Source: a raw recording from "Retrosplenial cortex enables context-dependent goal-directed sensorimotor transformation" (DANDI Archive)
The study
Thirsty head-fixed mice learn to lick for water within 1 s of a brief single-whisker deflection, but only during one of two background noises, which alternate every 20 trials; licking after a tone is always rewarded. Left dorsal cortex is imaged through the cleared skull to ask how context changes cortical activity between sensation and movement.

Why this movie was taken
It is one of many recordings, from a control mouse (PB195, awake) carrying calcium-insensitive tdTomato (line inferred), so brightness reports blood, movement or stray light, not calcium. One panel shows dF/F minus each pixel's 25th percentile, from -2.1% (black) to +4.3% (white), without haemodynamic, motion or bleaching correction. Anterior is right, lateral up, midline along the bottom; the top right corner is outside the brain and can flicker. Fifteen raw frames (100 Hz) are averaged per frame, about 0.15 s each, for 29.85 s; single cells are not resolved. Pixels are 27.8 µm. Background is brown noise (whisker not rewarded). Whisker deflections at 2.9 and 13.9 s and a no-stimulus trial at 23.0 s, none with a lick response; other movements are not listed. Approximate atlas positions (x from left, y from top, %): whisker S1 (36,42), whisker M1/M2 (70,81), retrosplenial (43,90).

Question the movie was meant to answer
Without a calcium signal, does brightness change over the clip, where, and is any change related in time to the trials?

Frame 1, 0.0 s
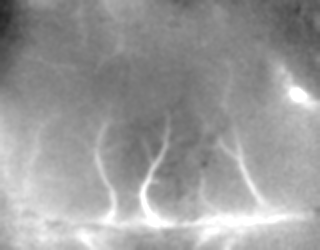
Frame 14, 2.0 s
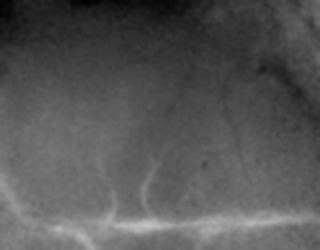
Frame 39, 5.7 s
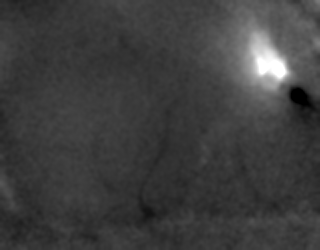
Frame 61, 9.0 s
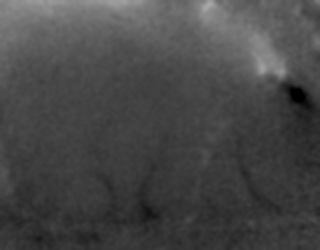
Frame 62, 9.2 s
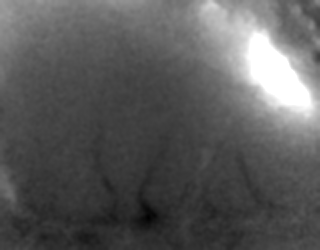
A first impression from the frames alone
Vein, tissue and anti-phase vessel may be one shared signal with three gains, as oxygenation changes would predict. Seen: when tissue is bright (14.3, 19.2, 28.1 s) the veins are brighter still and the patchy vessel lags below the tissue; when tissue is dim (11.4, 11.8 s) the veins are darker still and the patchy vessel stands above it. The notes found its contrast mirrors the tissue at about -0.94 without delay. That needs no artery dilating in opposition: a vessel whose own dF/F varies less than its neighbours gives the same mirror image. Known: arterial saturation varies much less than venous saturation. Inference: a gain order of vein above tissue above artery would fit a shared oxygenation change, with a slow venous lag. Against: some shared steps take 0.15 s, too fast for oxygenation, so illumination must follow a similar gain order at times; simple added light would favour dim vessels, probably including arteries.

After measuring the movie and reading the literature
Vessel brightness swings track each vessel's baseline brightness
In one mouse with no calcium signal, veins, tissue and a patchy streak brighten and dim together by different amounts; the dimmer structures swing more, and the streak looks brighter than its surroundings rather than like a dark artery, but what drives the shared change is untested.

Two decisive tests cannot be run: raw counts, which would give baseline brightness directly, and a second wavelength. The cause below is therefore inferred.

The observation holds. This control mouse carries tdTomato, so brightness cannot report calcium. In the main movie 3 of 3 veins swing more than neighbouring tissue (slopes 1.29-1.37) and one patchy streak swings less (0.75), with correlations of 0.96-0.99. Leaving out clipped frames changes little. The streak never opposes tissue: 127 of 127 sizeable slow steps share a sign. Its mirror image comes from subtracting a larger swing, so no artery need dilate in opposition.

The oxygenation reading is weaker. The order persists between successive 0.15 s frames, at 1.17-1.27 for veins and 0.82 for the streak, though a few small steps depart from it. Venous lags disagree in sign. In a second session 0 of 3 veins have slow gain above fast gain. Fast vein gain exceeds tissue in 4 of 4 other tdTomato movies, and the streak's fast gain is low in 2 of 2 others of this mouse. In one of these, within-trial slopes were weaker: one vein equalled tissue and the streak reached 0.93. Two other mice show no clear streak.

A plainer account is that the structures start from different brightness. Pixel noise in dF/F should be larger where baseline light is low. By that measure the streak is 27% and 21% brighter than its ring in 2 of 2 sessions tested against displaced masks; veins are dimmer clearly in 5 of 6 measurements, with one at the edge. Flat simulated baselines gave no such difference. So the low-gain structure is probably not a dim artery; what it is remains unknown.

What drives the shared swing is open. Evenly added light predicts a gain-baseline slope of -1. After correction for noisy baselines it is -0.93 in one case but -1.32 to -1.42 in three, which speaks against added light alone. Blood absorption, with bloodier pixels both dimmer and more variable, fits at least as well. Baseline reliability is low, so these slopes are rough. Dividing by F0 can itself create unequal gains, and averaging may fold heartbeat into the fast band.

A slow part shared by 3 of 3 veins, up to about 1%, remains; movement was not recorded. The nearest paper opened, PMC12119086, already attributes indicator-free fluorescence changes to blood. What remains is one mouse's vessel ranking and its tie to inferred baseline. The source-paper passages read do not report it.

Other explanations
1. Shared oxygenation, vein > tissue > artery (first reader). For: main-movie slow vein slopes exceed fast ones; veins share a slow residual; 563 nm excitation, 645/110 emission can favour deoxyhaemoglobin (established knowledge). Against: order persists at frame-to-frame speed; no consistent lag; in the second session 0 of 3 veins have slow above fast; the putative artery appears bright. About 10% as main cause, about 50% as contributor to the slow vein residual.
2. Blood-volume or pressure change weighted by absorption. For: baseline slopes steeper than -1 in 3 of 4; difference spectrum has power near 2-2.7 Hz, where breathing or aliased heartbeat could fall. Against: the 12.2 s step is large and abrupt. About 45% as source of the shared signal; not separable from light with one wavelength.
3. Evenly added stray light. For: fast gain x baseline 1.02-1.12 in main, slope -0.93. Against: products 0.94-1.21 in the second session, 3 of 4 slopes steeper than -1. About 20% alone.
4. Multiplicative lamp change only. Predicts slope 1; excluded as whole account.
5. Artery dilating in anti-phase. Opposite absolute sign in 0 of 127 steps; about 3%. Diameter not measured.
6. Focus or brain motion. Paired edges not seen in slope maps; defocus would alter bright-streak and dark-vein contrast in opposite senses, so a part cannot be excluded; not tested; about 15% as contributor.

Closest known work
Nearest opened: PMC12119086 (passages). Calcium-independent GFP fluorescence changes in mouse cortex, attributed mainly to blood occluding light by volume and oxygenation. Same: blood-related change in an indicator-free signal. Left over here: the ranking of veins, tissue and one bright streak, and its relation to noise-inferred baseline, in one mouse; an example rather than a new principle.
PMC11931294 (passages): reflectance imaging in awake mice; locomotion first lowers total haemoglobin in draining and meningeal veins. Same: vein-specific signals near the sinus, a candidate for the slow vein residual. Differs: multi-wavelength, no tdTomato.
PMC7647397 (passages): models vessels shading widefield fluorescence. Same: why veins are dim. Differs: simulation, no gain over time.
PMC11177117 (passages): haemoglobin modulates fluorescence; uses reflectance channels. Differs: method paper.
Valley et al. 2020: seen as a citation only; searched for, not found.

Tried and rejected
First alignment of rec_16214281 failed (r 0.11) and its numbers were dropped; a second on local gain worked. Direct baseline from raw counts: unavailable in dF/F movies. First noise map could leak vessel gain into noise; components were regressed out and simulated. Uncorrected pixelwise slopes were diluted; split-half correction then went against even addition in 3 of 4. Residual lag as oxygenation test: signs disagree. Low-gain mask in PB196 had slope 1.00 (slow) and baseline 0.97, rejected. Isosbestic comparison: one wavelength only. Diameter: not attempted. Vessel-wall labelling in PV-Cre mice: search gave no test of the streak.
Processing: dF/F division by F0 is itself what turns unequal baselines into unequal gains. Percentile subtraction shifts contrast but not slopes. Averaging 15 frames folds heartbeat into the fast band. Clipping barely matters. The 30 s excerpt limits slow cycles to a few, so slow slopes rest on few events.

